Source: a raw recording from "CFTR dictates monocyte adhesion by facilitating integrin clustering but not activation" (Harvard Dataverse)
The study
The authors ask how CFTR, the channel mutated in cystic fibrosis, affects monocyte adhesion and the integrins that mediate it. Flow-chamber assays were run on three days, with or without the chemokine CCL2 and with 0, 10 or 50 µM CFTR inhibitor.

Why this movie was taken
It is one of several short fields recorded for the adherence assay in this condition; 'Adherence' names the assay, not each cell's behaviour. Unlabelled monocytes (source not recorded; other folders use human blood monocytes) are in a chamber that the paper describes as coated with P-selectin and ICAM-1. Inhibitor compound and timing are not recorded; no addition during filming is recorded. Greyscale is transmitted light with DIC-like relief, not fluorescence, so integrins cannot be seen. Dark bands at top and bottom appear to be channel walls. Single panel, 512 x 512 px, about 0.97 µm per pixel (inferred); 30 raw frames, 0.1 s apart (inferred), 0 to 2.9 s, no printed clock, no registration or shading correction. Shear stress and time since flow began are unknown; cell density differs between fields.

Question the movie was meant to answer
With CCL2 and 50 µM CFTR inhibitor, which monocytes stay in place and which move during the recording, and how?

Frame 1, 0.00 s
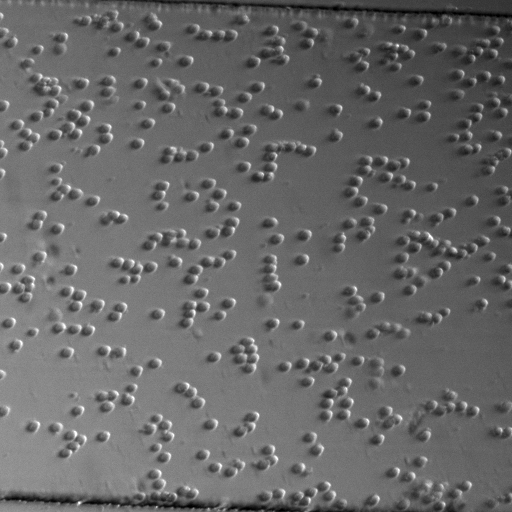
Monocytes are settled on a floor that mimics inflamed endothelium. P-selectin there can catch PSGL-1 on a passing cell through fast, short-lived bonds that let it tether and roll. ICAM-1 offers a firmer hold to β2 integrins such as LFA-1 and Mac-1, but only once they shift to a high-affinity shape. In monocytes generally, CCL2 triggers that shift by signalling through CCR2 from inside the cell. The experiment asks whether chemokine-driven adhesion needs CFTR, an anion channel, by adding 50 µM inhibitor; earlier work on cystic fibrosis monocytes described a specific defect in agonist-dependent integrin activation (reviewed in PMC8699441). If integrin adhesion fails, more cells should roll or detach; if it survives, more should hold against flow.

At the start, nearly 300 cells already lie on or near the floor. Most are compact and round, about 12 µm across, with no obvious spreading, so they are probably at an early stage of contact. Many sit in short strings and small clusters, perhaps because captured cells help catch others or because cells arrived already clumped. Cells in a few clumps are smeared along the channel axis, so those groups are probably already moving during the exposure, while some faint round outlines lie out of the focal plane. A single frame cannot separate arrested from slowly rolling cells, and integrin state is invisible here.

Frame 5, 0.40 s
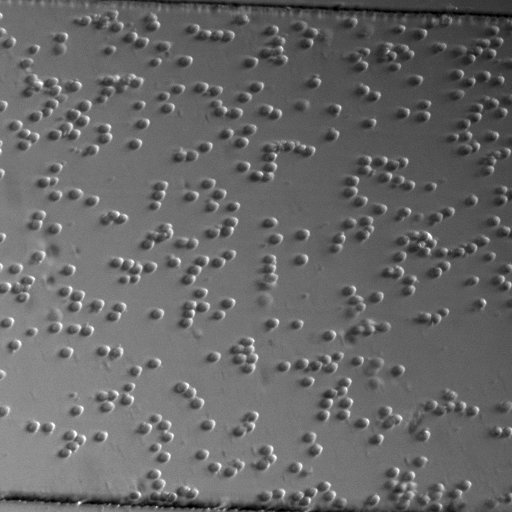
The monocytes are under flow and split by how firmly they hold. Most individuals barely shift in 0.4 s; the median advance is about 0.6 µm (1.5 µm/s), always the same way, while a few singles creep 5–7 µm (roughly 12–18 µm/s) without losing contact. That slow travel fits rolling, in which P-selectin–PSGL-1 bonds break at the rear as new ones form ahead; near-still cells may have integrin support, but this interval is too short to prove arrest.

Some groups move far more. A large clump beside the lower wall advances about 20 µm while its cells reshuffle, so it stays in contact with the floor and with itself as it goes. In one short string, two cells let go between 0.1 and 0.2 s and leave a downstream blur while their neighbours stay. A nearby clump pauses at 0.1–0.2 s, then shifts about 35 µm at 0.3–0.4 s and comes up against downstream cells. Cells elsewhere also pile onto those ahead, so held monocytes probably act as obstacles or catch others through PSGL-1–L-selectin contacts. Clustering thus seems to be actively remodelled by flow, but without a control field none of this can be credited to CFTR inhibition.

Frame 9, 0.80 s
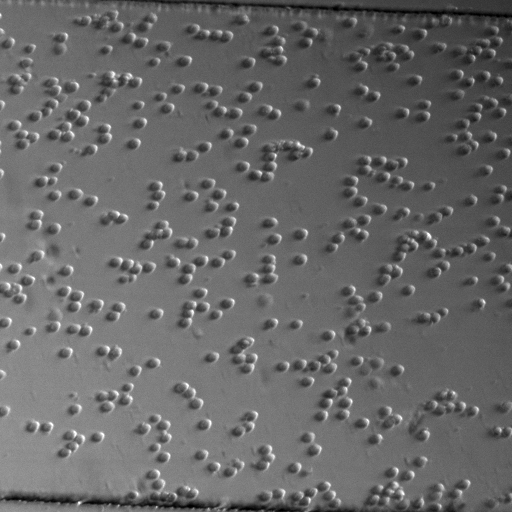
Firm grip, slow creep and sudden steps now persist side by side, and some sudden movers are slowed again after a step. In this interval the typical monocyte advances only about 0.7 µm (under 2 µm/s), the fastest singles about 4 µm (10 µm/s), as expected for rolling; but small advances add up, and only about a third are still within 1 µm of where they were at the start. Neighbours can differ: in one three-cell string one end cell creeps about 5 µm, the other about 2 µm and the middle cell not at all, so bond number or strength probably varies from cell to cell under similar flow.

The larger moves are abrupt. A compact group near the downstream end stays put until about 0.6 s, blurs at 0.7 s, then reappears roughly 15 µm downstream still together, so its cell–cell contacts apparently outlast its hold on the floor. At 0.5–0.6 s a cell leaves a vertical pair, steps about 20 µm and comes to rest beside another pair. Brief failure of a few load-bearing bonds, followed by fresh P-selectin tethering or contact with held cells, could produce such steps. The clump beside the lower wall advances about 15 µm more, still as one group. Holding could reflect integrins, but P-selectin bonds alone remain possible.

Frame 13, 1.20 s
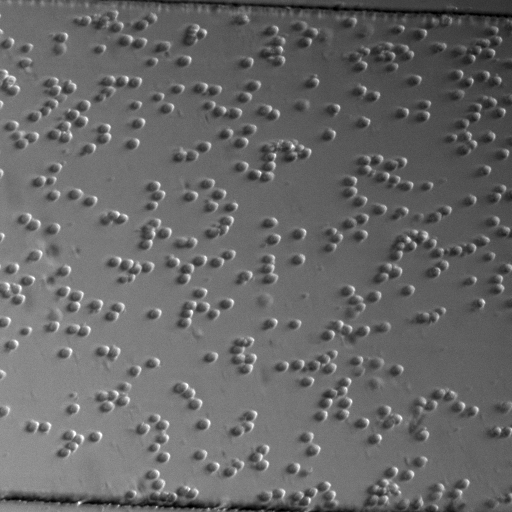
Short-range release and re-capture dominates this interval: monocytes lose their grip on the floor, travel a cell diameter or two, then stop against cells that are still holding. Near one channel wall, a string keeps its downstream end in place until about 1.0 s; the cells behind it then blur and reappear by 1.2 s packed against that end, a shift of up to roughly 25 µm. In a neat pair, one cell swings about 11 µm around its partner at 1.0–1.1 s and stays beside it.

The partner itself barely moves, so it probably works as an anchor, either by simple obstruction or through PSGL-1–L-selectin contact. Other clumps also shed or shuffle cells downstream, while the travelling clump beside the lower wall slows to a few micrometres. Creep continues in most other cells at about 1.5 µm/s, with a few singles covering 3–6 µm, so by 1.2 s only about a fifth of the cells that can be followed remain within 1 µm of their starting place. Staying put partly depends on neighbours, so it cannot be read as integrin activation alone.

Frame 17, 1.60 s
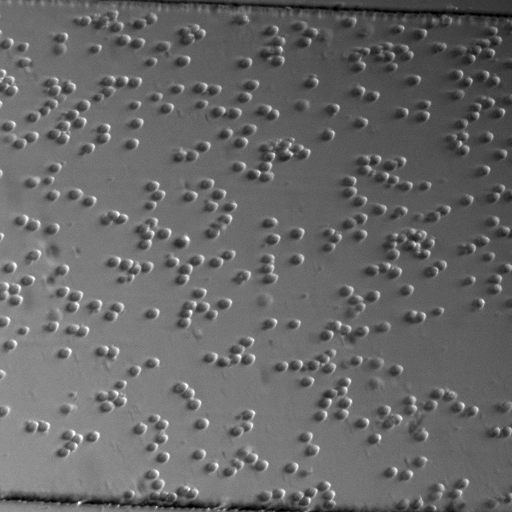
Adhesion now fails outright in one place: the clump of roughly eight to ten monocytes beside the lower wall, which had been travelling along the floor as a group, blurs at 1.3 s and is gone by 1.4 s, with no sign of re-settling nearby, while two cells just above it stay. A clump catches more drag than a single cell and may be held by only a few floor-bound members, so losing their bonds could free the whole group. Whether it left the field or lifted into faster flow is unseen.

Elsewhere, release is still followed by capture. An arch-shaped cluster holds its upstream-facing hollow until cells from the string behind it break away around 1.5 s and pack inside, about 25 µm downstream. One cell leaves a small cluster around 1.4 s and stops about 22 µm on, against a formerly lone cell.

Most other monocytes creep at about 1.5 µm/s and only a few singles reach 4 µm or more in 0.4 s (roughly 10 µm/s or faster), so fast travel comes mainly from group release. Group membership can favour capture or collective loss, whatever the integrin state.

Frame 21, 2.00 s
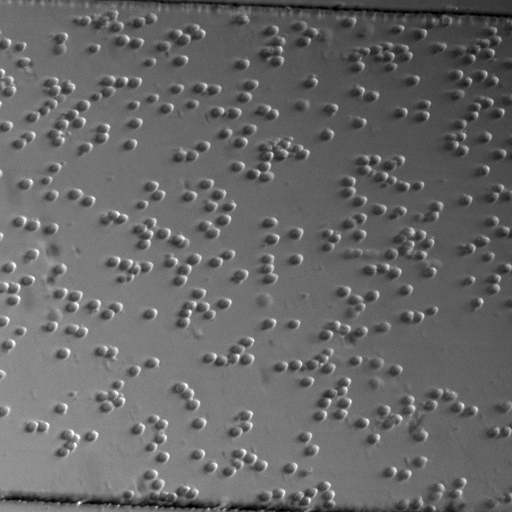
Capture here proves short-lived. Around 1.7 s two monocytes break from the downstream side of the arch-shaped cluster, now packed, and blur. By 1.8 s they sit in a row about 15–30 µm on, just past a cell that stays put. They hold through 1.9 s, then streak downstream again at 2.0 s while that neighbour remains. Because it lies upstream of them, it cannot have blocked their path. Their pause most likely came from bonds to the floor, to that cell, or both, probably quick selectin bonds, with no firm integrin arrest established.

Near the upper wall, a compact clump loosens and extends downstream until its leading cells meet a lone neighbour. In a diagonal string, one cell moves about 14 µm past the lowest member at 1.8–1.9 s and stops beside it.

Away from these events most monocytes keep creeping, typically about 0.6 µm in 0.4 s (1.5 µm/s), while a few singles cover 6–9 µm (about 15–22 µm/s), consistent with rolling; only about one followed cell in seven is still within 1 µm of its starting place. The effect of CFTR inhibition cannot be judged from this field alone.

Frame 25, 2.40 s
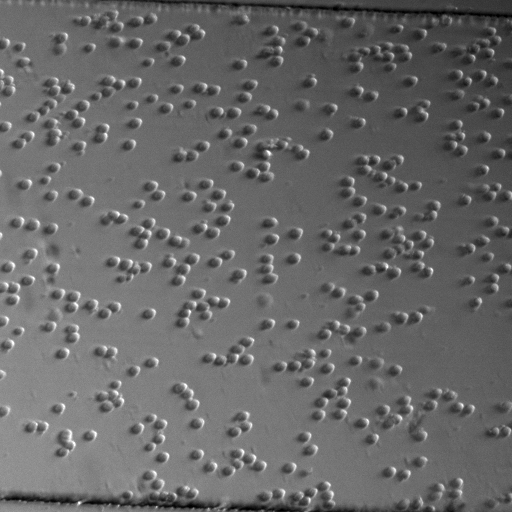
Monocytes that had just been lost are being caught again, so short-lived capture repeats along the flow path. The pair streaking at 2.0 s is stopped by 2.1 s, about 17 µm beyond where it had paused, against a three-cell cluster, and is still there at 2.4 s. This time cells lie directly downstream, so obstruction may help any selectin bonds.

A lone cell shows how abruptly adhesion can fail: it stays nearly in place until 2.2 s and is gone at 2.3 s. By 2.4 s a new cell sits on the downstream side of another monocyte about 75 µm away. If they are the same cell, it travelled at least 375 µm/s, far faster than rolling, then was caught just past a held neighbour, as in secondary tethering through PSGL-1–L-selectin.

The arch-shaped cluster, packed at 1.6 s, meanwhile spreads downstream, and a separate hook-shaped cluster farther downstream loses its packing as inner cells shift and one apparently overlaps another. Most other cells creep a micrometre or less in 0.4 s, and only a few exceed 4 µm; firm integrin arrest remains unproven.

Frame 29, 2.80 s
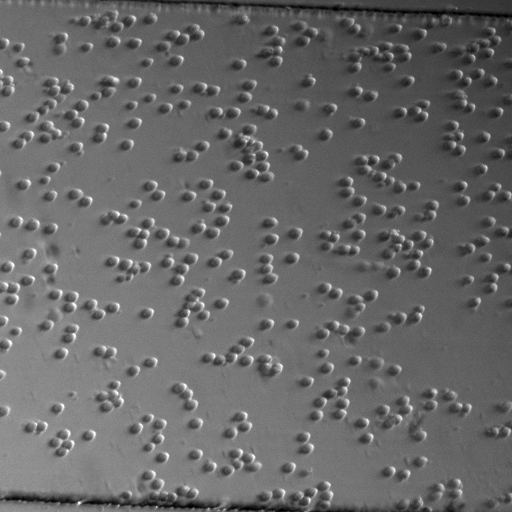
Released monocytes again re-form tighter groups against held neighbours, but capture and release still coexist. In a short string, the rear cells blur at 2.5 s and the front ones at 2.6 s; by 2.7 s they are packed about 15–30 µm downstream beside another string. Release of the rear cells probably loaded those ahead and broke their bonds too. Cells of the hook-shaped cluster likewise break away around 2.7 s and are crowded against cells ahead, roughly 30 µm on, by 2.8 s. Apparent overlaps suggest some now rest on neighbours rather than the floor.

Conversely, in a row of three, the two downstream cells streak away at 2.8 s while the upstream one stays, so grip probably differs even within a row.

Most other monocytes still creep at about 1.6 µm/s, while a few singles cover 3–6 µm (about 7–15 µm/s). By now about one in ten of the cells that can be followed remains within 1 µm of its starting place, and the median has moved about 5 µm. Rare near-stationary holding, common slow rolling and brief recapture thus coexist under CCL2 plus inhibitor; the short recording cannot prove integrin arrest or show what CFTR contributes.

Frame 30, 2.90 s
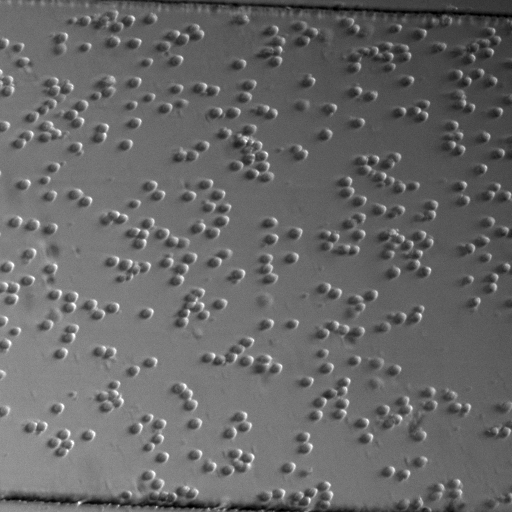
In the final tenth of a second, one release leads to loss and another to capture, while most monocytes show no clear shift in so short a time. The two cells that streaked away at 2.8 s are gone from that stretch with no obvious re-capture nearby. Their former upstream neighbour has not moved, so its own bonds to the floor must have held it without them.

In a small cluster near the lower wall, the blurred upstream cell moves about 8 µm (roughly 80 µm/s) and tucks in among its neighbours, faster than the creeping singles. The held cells probably block it, with or without PSGL-1–L-selectin bonds. In the group packed at 2.7 s, an overlapping outline disappears, leaving three separate cells, so contact on top of neighbours can be fleeting. A few singles blur and may be starting to let go.

A few others creep 1–3 µm, consistent with rolling. Over the whole 2.9 s only about one in ten of the cells that can be followed has stayed within 1 µm, and the typical cell has advanced about 6 µm. Staying put that long is compatible with integrin arrest but does not prove it, and the inhibitor's effect needs matched control fields.

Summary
Monocytes on a P-selectin/ICAM-1 floor are held by two kinds of bond: quick P-selectin–PSGL-1 bonds that allow rolling, and β2-integrin–ICAM-1 bonds that, once chemokine-activated, can arrest the cell. From 0 to 2.9 s most cells that could be followed crept downstream slowly, typically about 2 µm/s, with a few bursts of 10–22 µm/s, as expected for rolling; only about one in ten stayed within 1 µm. A third behaviour was abrupt release: cells jumped one or more diameters and often stopped against held neighbours (1.0–1.2 s, 1.5 s, 2.7–2.8 s). Capture was often temporary. Two cells released around 1.7 s paused at 1.8–1.9 s, streaked away at 2.0 s, and were caught again by 2.1 s. A clump of about eight to ten cells travelled along the lower wall as a group, slowed, then disappeared between 1.3 and 1.4 s without visible re-settling. An arch-shaped cluster was packed by cells from behind at 1.5–1.6 s and then spread downstream, while a separate hook-shaped cluster loosened by 2.4 s and collapsed onto cells ahead by 2.8 s. Adhesion was thus a shifting balance of hold, roll, release and recapture, shaped partly by neighbours.

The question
Partly. The movie shows three behaviours under CCL2 plus 50 µM inhibitor. Of 189 cells followed throughout, 18 moved less than 1 µm; the median advanced about 6 µm and the fastest tenth 13 µm or more. The rest of the movement came from cells, often in strings or clumps, that let go suddenly and were either recaptured (1.2, 1.6, 2.1, 2.8 s) or lost from view (1.4, 2.9 s). Holding for 2.9 s does not prove integrin arrest, because P-selectin bonds or blocking neighbours could also hold a cell. Two sister fields of this condition look alike (5–7% within 1 µm, medians 6–8 µm), and so do two same-day fields without CCL2 or inhibitor (8–12%, medians about 7 µm), so slow creep is not special to this treatment. The one inhibitor-only field examined had just 21 cells to follow. This field holds more cells than any of the others, but loading and flow time are unknown. Without a CCL2-only field and a known shear stress, the movie cannot show what CFTR inhibition changed.

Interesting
1. Release may spread through strings. At 2.5–2.6 s rear cells moved before those in front, suggesting that a freed cell loads its neighbours. Confidence: moderate for the order, low for the cause. Test: film faster, and compare sparse with dense fields at a set shear.

2. Held monocytes seem to catch others even when they do not block the path. At 1.8–1.9 s two cells paused just downstream of a held cell, which could reflect PSGL-1–L-selectin bonds or simply floor P-selectin. Confidence: high for the pause, low for the molecules. Test: block L-selectin or PSGL-1, and P-selectin separately.

3. Creep is stop-and-go. One single covered about 10 µm by 0.8 s but only about 1 µm after 2.4 s, while others sped up late and the median creep stayed level. Falling flow is therefore an unlikely cause; changing numbers of selectin or integrin bonds on each cell could explain it. Confidence: high for the uneven travel, low for the cause. Test: track singles for longer with bead-measured flow, with and without β2-blocking antibody and inhibitor.

